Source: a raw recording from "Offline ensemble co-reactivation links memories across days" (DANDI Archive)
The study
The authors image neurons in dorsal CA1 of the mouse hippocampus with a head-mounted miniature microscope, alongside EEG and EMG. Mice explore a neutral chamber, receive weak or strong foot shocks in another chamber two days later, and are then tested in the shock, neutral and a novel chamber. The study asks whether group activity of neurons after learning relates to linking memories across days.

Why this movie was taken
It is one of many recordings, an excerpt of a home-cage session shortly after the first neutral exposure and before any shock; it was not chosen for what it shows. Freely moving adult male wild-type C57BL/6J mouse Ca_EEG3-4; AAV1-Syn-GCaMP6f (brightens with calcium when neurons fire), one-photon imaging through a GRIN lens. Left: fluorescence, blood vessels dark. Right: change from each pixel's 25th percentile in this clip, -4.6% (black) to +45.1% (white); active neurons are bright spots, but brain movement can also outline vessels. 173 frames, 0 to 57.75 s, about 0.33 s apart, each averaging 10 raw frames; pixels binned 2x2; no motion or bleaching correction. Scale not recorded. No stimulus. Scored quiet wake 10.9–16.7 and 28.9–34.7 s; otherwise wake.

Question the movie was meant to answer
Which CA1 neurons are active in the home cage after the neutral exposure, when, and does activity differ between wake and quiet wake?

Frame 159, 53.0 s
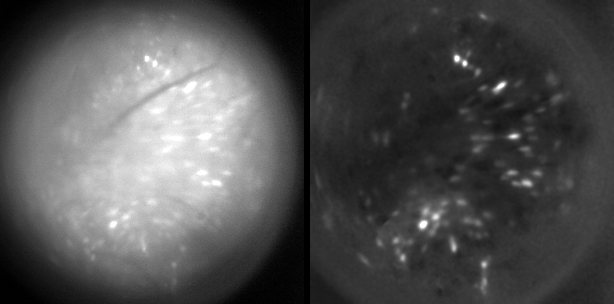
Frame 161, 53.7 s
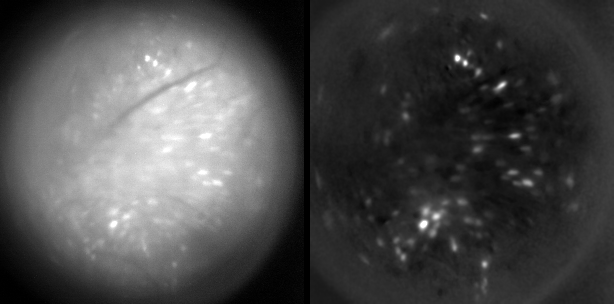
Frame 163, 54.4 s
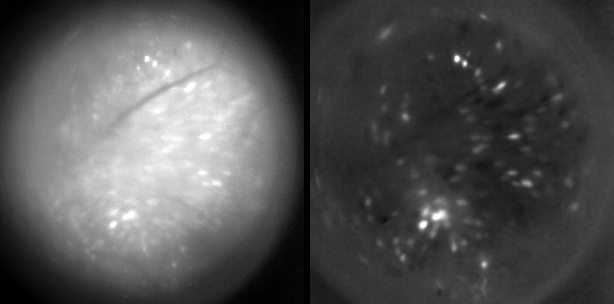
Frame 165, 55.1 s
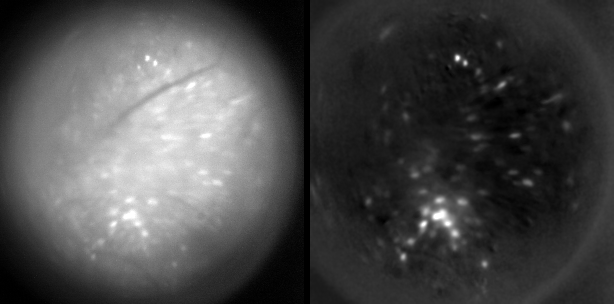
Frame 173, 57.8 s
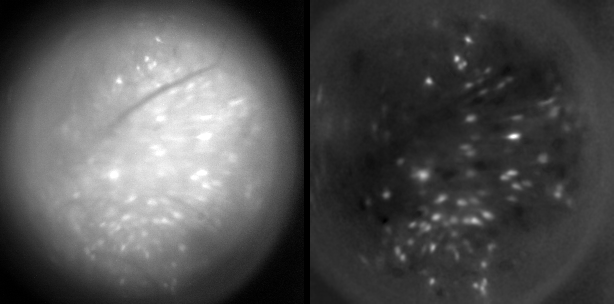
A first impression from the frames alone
A local burst lasting about 3 s with a halo recruits neighbours stepwise and outward; it could be a slow local calcium wave. Seen: a few lower-group cells lead by 52.4 s and most of the patch brightens by 53.0 s. The strongest signal moves from the leading soma to touching cells by 54.4 s, then to a chain further outward by 55.1 s, and fades from 56.1 s. A broad haze accompanies it, while most of the rest of the field tapers. Established: confined calcium waves that travel slowly through hippocampal tissue have been reported after viral synapsin-driven GCaMP expression, the type of labelling used here. Inference: besides shared CA3 or entorhinal input, the stepwise recruitment, confinement and haze fit a small event of that kind. If so, some co-activity could come from expression rather than memory. It is shorter and sparser than a full wave front, so ordinary co-firing remains likely.

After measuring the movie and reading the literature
A local two-step burst, not a slow wave
In one recording a small patch of hippocampal cells lit up together for about three seconds, in two quick steps with a haze around it, and 13 timed cells showed no outward spread; local brightenings at least as large occurred in three of four other recordings from this mouse, but their cause is untested.

What is missing comes first: the cause could not be tested. There is no 30-Hz data, EEG or home-cage movement here, and in four behaviour clips 62 local onsets were not significantly tied to stillness or freezing.

The burst itself is real. Patch dF/F reaches 0.14 near 53 s and 0.21 near 55 s, while tissue 50-120 px away stays at or below about 0.05. Motion is too small to explain it. It is only just the clip's largest local excursion, and a scan of cell onsets does not single it out.

Recruitment is stepwise, as the reader saw: 8 of 13 timed cells start in frames 157-159 and 5 of 13 in 162-164. It is not measurably outward. Timing is unrelated to distance from the leading soma or the centre, no plane fits, and the two groups occupy the same ground. With real noise, radial fronts of 50-400 um/s would be detected 96-99% of the time and 77% at 25 um/s; planar fronts are weaker at the extremes, 58% at 25 and 57% at 400 um/s. A 10 um/s front would reach only one or two of 15 cells in the time available. Two things lean the other way: the bright centroid drifts at about 20 um/s, largely as the second volley joins, and within the first volley right-hand cells tend to lead, not significantly (n=7). Published microwaves move at 5-25 um/s. I put a slow wave at about 8%.

The haze is about four to six times what glow from the visible somata predicts and pulses with both volleys. Out-of-focus neurons and neuropil, stacked by one-photon imaging, are the likely source (inference). Averaging ten frames could hide a very fast sequence but not make the patch.

Peaks as large occur in 3 of 4 other movies of this mouse, 14 in all, 11 in the lower-left quadrant; none in 602 or in the one other mouse. Their haze and step timing were not measured. One, in 610, ignites within a second and stays bright for about four. That event, more than the target, is worth checking against EEG.

Clustered co-firing is the best account (about 65%); a hyperexcitable patch remains possible (about 20%). The source paper reports offline population bursts, and local CA1 ripples with distinct assemblies are known. The nearest paper is the microwave report, PMC11265795. What is left as new is small: a fast, hazy, two-volley local burst in one mouse.

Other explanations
1) Slow aberrant calcium microwave (~8%). For: AAV1-Syn, final titre ~7e12 gc/ml, at least ~4 weeks of expression by the schedule, patch ~200 um, drift ~20 um/s. Against: 0 of 4 position-timing fits significant in 13 cells, with a 25 um/s radial front detected 77% and a planar one 58% of the time; at 10 um/s too few cells would be reached; ~3 s long. The microwave paper lists GCaMP6f only in neocortex.

2) Local hyperexcitable patch, fast rather than slowly travelling (~20%). For: 14 peaks as large in 3 of 4 other movies of this mouse; in 610, area above 0.15 dF/F (smoothed) goes 0 -> 928 -> 6343 px in frames 61-63 and stays high ~4 s. Against: foci differ, only one event is that extreme, no field potential, 0 peaks in 602.

3) Fast travelling front above ~200 um/s (~4%). Timing at 0.33 s detects planar fronts only 57-78% of the time; but the two-volley gap and interleaving do not fit one front.

4) Movement or focus (~1%): vessel shift 0.1 px or less, sharpness nearly constant.

5) One out-of-focus cell making the haze (~2%): many separate somata with different onsets.

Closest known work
Nearest: PMC11265795 (opened, passages): Ca2+ microwaves after AAV-synapsin indicators in CA1/CA3. Same: promoter, virus class, region, confinement. Differs: 5-25 um/s, plateau-like; ours is ~3 s, two volleys, no measured spread. Left as new: only a fast local burst with haze in one mouse.
PMC11666460 (opened, passages): source; offline bursts of many co-active cells; no spatial order in passages read.
PMC9640218 (opened, passages): CA1 ripples can be local or global, stationary or travelling, with distinct assemblies. Same: local recruitment. Differs: field potentials recorded there, none here.
PMC5604087 (abstract only): interictal-like events in GCaMP6 transgenic lines; cortical.
PMC12517686 (abstract only): ~25-ms synchronous CA1 ensembles by voltage imaging; other timescale.

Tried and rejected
- Onset against distance, planar front, nearest-neighbour timing: no order.
- First power simulation was too optimistic; replaced by real noise, which lowers planar detection at 25 and at 200-400 um/s.
- Position permutation on clipped z-scores: null saturated by single noisy cells; discarded.
- Co-onset scan: target not significant; a 610 cluster is (10/15 cells, 0.67, null 95% 0.50). Clusters in 603 and 608 reach or exceed one null's 95% but are small or marginal.
- Bursts tied to immobility: looked likely by eye, not significant.
- Fixed assembly outside the burst: correlations weak and inconsistent with distance.
- A check returned nothing (rerun as 20 and 25); a check stopped partway (simulation rerun as 40).

